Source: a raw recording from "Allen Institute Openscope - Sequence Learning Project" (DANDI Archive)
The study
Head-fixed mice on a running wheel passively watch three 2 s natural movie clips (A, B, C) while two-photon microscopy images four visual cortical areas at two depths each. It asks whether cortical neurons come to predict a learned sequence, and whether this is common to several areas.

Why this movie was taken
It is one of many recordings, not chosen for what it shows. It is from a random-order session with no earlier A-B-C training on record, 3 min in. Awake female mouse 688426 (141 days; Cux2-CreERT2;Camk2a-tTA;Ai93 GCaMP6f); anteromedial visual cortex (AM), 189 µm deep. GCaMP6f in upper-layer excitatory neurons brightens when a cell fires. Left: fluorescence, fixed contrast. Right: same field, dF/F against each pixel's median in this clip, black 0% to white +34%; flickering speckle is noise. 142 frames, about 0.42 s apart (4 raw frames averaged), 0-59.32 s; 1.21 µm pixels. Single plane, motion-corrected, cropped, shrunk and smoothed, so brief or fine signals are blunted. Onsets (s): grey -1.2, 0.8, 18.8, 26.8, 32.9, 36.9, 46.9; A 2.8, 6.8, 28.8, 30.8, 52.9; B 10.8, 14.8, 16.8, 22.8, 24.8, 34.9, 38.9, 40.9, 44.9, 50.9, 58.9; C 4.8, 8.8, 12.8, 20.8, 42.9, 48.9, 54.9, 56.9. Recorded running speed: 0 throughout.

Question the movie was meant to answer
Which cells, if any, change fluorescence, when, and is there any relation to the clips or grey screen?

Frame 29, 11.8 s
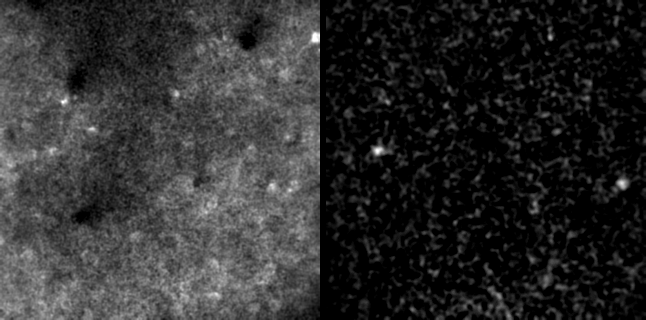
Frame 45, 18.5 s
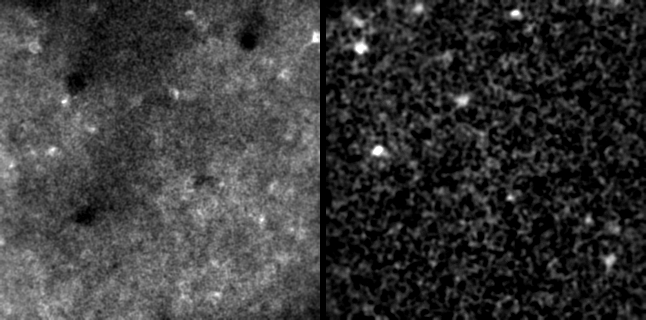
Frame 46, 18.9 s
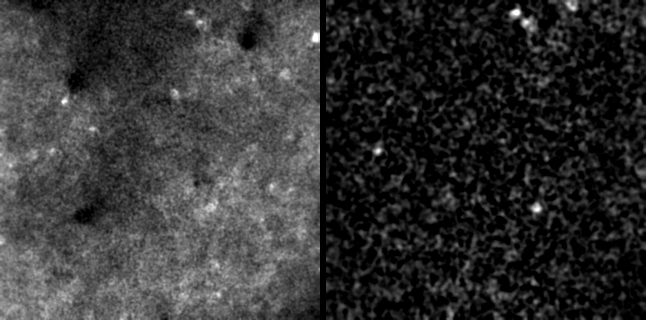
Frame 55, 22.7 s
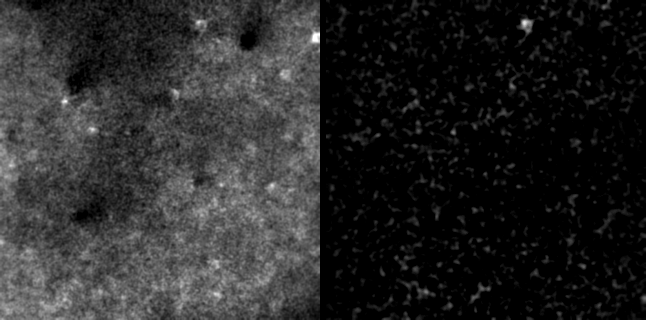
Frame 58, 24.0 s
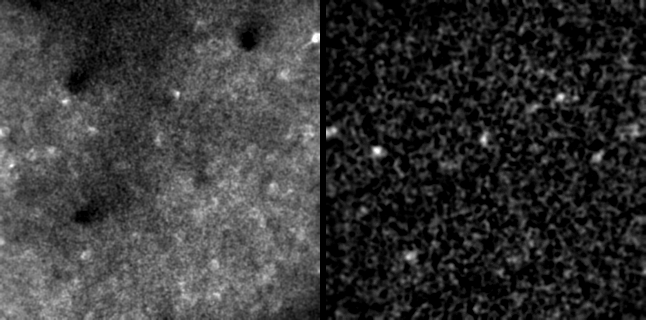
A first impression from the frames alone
Early response to clip B that may depend on what came before. Seen in the movie and notes: the cell rises within the first second of B in 8 of 11 presentations and in none of five As. Split by predecessor, it responds in 7 of 8 Bs that follow C or grey but in only 1 of 3 that directly follow B, and that one (25.2 s) is among the weaker responses. The only failure without a repeat is the first B in the clip (10.8 s), and the cell shows no event in any sampled frame before 13.0 s. Inference: the cell combines B-onset drive with short-term adaptation, or with sensitivity to change. Surprise is unlikely to be the full explanation in a random-order session. Only three repeats exist, so chance remains open.

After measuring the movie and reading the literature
Cell fires at one film clip's start
A single nerve cell in a mouse's visual cortex fired just after one film clip began on 8 of 11 showings, and on only 1 of the 3 showings that directly repeated the clip, which is too few to tell a response that tires from chance.

The test that would decide this, every B in the session split by predecessor with pupil and gaze, could not be run: only a 59 s excerpt of this session and area is available. With 3 repeats, Fisher's test has about 23% power even if the observed rates are true.

What is seen is one real, active cell near the top edge. Its soma and dendrites brighten together while the surrounding tissue stays flat. It rises by 40-85% within about half a second of clip B on 8 of 11 presentations and on none of five As. No circular shift of the trace reached this locking (0 of 132), even against the best of 50 ROIs; corrected label permutation gives p=0.035 on the window mean but 0.087 on the peak. The first reader's tally holds: 7 of 8 Bs after C or grey evoke a response, 1 of 3 after B. The cell is not exclusive to B: it also fires early in some Cs (72% at 13.04 s), late in one, and weakly in one grey period. It is an onset cell that favours B.

The cause of the repeat deficit is untested. Fisher gives p=0.15, amplitude tests 0.042 one-sided and 0.085 two-sided. For it: amplitude tends to grow with time since the last B (rho 0.60, p=0.06), and a second B-preferring cell gave nothing clear on 3 of 3 repeats. Against it: the excerpt's first B failed with no earlier B shown; the 24.8 s repeat matched the B it followed; the second cell also missed 4 of 8 other Bs. The cell's own recent firing does not predict failure: its largest response came 2 s after another large event. If the deficit is real, it more likely lies in the inputs or the image change than in fatigue of this cell (inference).

It does not generalise here. Pooled suppression is significant in 0 of 4 other random-order movies and reversed in one, an AM movie; among clip-selective cells repeats are weaker in 7 of 22 there, against 3 of 3 here. The same soma was very likely recovered in a training session five days later (local correlation 0.92). B locking was not evident (2 of 10 Bs, 4 of 10 Cs). Running and session differ and there are no B-B pairs, so this does not test repetition.

Frame averaging could hide a small response on a repeat but not create the large ones; the excerpt length is the main limit.

No source paper was found. Suppression by a matching predecessor is known in mouse V1 (PMC10724159; PMC12803279), as is variability of movie responses (PMC8397750). What would be new is only a single AM cell with 2 s natural clips, and that is not established.

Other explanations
1. Chance failure at roughly 73% reliability. For: tests of 0.04-0.15, unexplained miss at 10.8 s. Against: both other misses are repeats. About 53%.
2. Stimulus-specific input adaptation. For: direction, interval trend, published precedent in V1. Against: 24.8 s response; n=3; other movies. About 25%.
3. Image-change drive (B-to-B may be a smaller change at the cut). For: some C onsets after B or grey also drive the cell. Against: 0/5 A onsets and at most 1/6 grey onsets do. The clips were not available, so untested. About 14%.
4. Cell-intrinsic fatigue after its own firing. Against: the 85% response at 15.15 s follows a 72% event 2 s earlier; 24.8 s follows two events; prior own activity does not predict response (rho -0.21, p=0.55). About 4%.
5. Arousal or eye movement, acting through rival 1. Running was 0 throughout; population activity before B does not predict response (rho 0). Pupil and gaze untested.
6. Prediction or surprise. In a random-order session with no training on record, B-to-B is not less surprising by design. About 2%.
7. Artefact (neighbour bleed, motion, flicker, projection). Under 2% for the main events.

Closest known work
NEAREST: PMC10724159 (opened, passages): mouse V1 populations, gratings and 333 ms movie segments. In the grating analysis suppression is greatest when the previous stimulus matched, and stimuli more than 2 s back no longer matter. Same: suppression by a matching predecessor. Differs: V1, populations, brief stimuli. Left as new: only a possible single-cell example in AM with 2 s natural clips, not established here.
PMC12803279 (opened, passages): V1 L2/3 two-photon; responses to a repeated A strongly suppressed and attributed to stimulus-specific adaptation. Differs: 500 ms gratings, trains of repeats, V1.
PMC8295255 (opened, passages): movie timescales in rat visual areas plus Allen mouse data including AM; discusses adaptation; no clip-repeat test in the passages read.
PMC8397750 and PMC8397766 (opened, passages): V1 responses to natural movies are sparse and vary across trials and sessions; bears on the chance rival and on the change 5 days later.
PMC10849505 (opened, passages): V1 sequence learning; before training, activity falls when B is held on screen. Differs: held stimulus, 250 ms elements.
PMC7043888 (opened): no matching passage found.
PMC9981605, PMC13648692, PMC11787536: abstracts only, adaptation and expectation in mouse visual cortex.

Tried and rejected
- Neighbour contamination: separate times.
- Neuropil, flicker, drift: ring flat.
- Late response on repeats: none in the full 2 s.
- Own-firing and population-activity covariates: no relation, but n=11.
- Population repeat suppression: inconsistent sign; 7/22 selective cells in other movies weaker on repeats, and some V1 cells equal or stronger (e.g. 112 vs 96%).
- Cross-session match: whole-field r=0.76, local r=0.92 at a 6 px shift, so very likely the same soma despite nominal 189 and 173 um. B locking p=0.27; C circular-shift p=0.03, C vs rest permutation p=0.064; running differs, and clip labels are assumed to mean the same clips.
- Multiple-ROI correction: p=0.035 (mean), 0.087 (peak), 0/132 shifts.
- Projection, averaging, excerpting: the movie is a single plane, not a z-projection. Averaging 4 raw frames and smoothing can hide a brief or small response, so a 'silent' repeat means no event above about 15%, not no spikes; it cannot create the 40-85% events. The 59 s excerpt is the main limit: it fixes n=3 and hides earlier Bs, so 'first B' means first in the excerpt.
- First registration attempt failed on a software argument, redone.

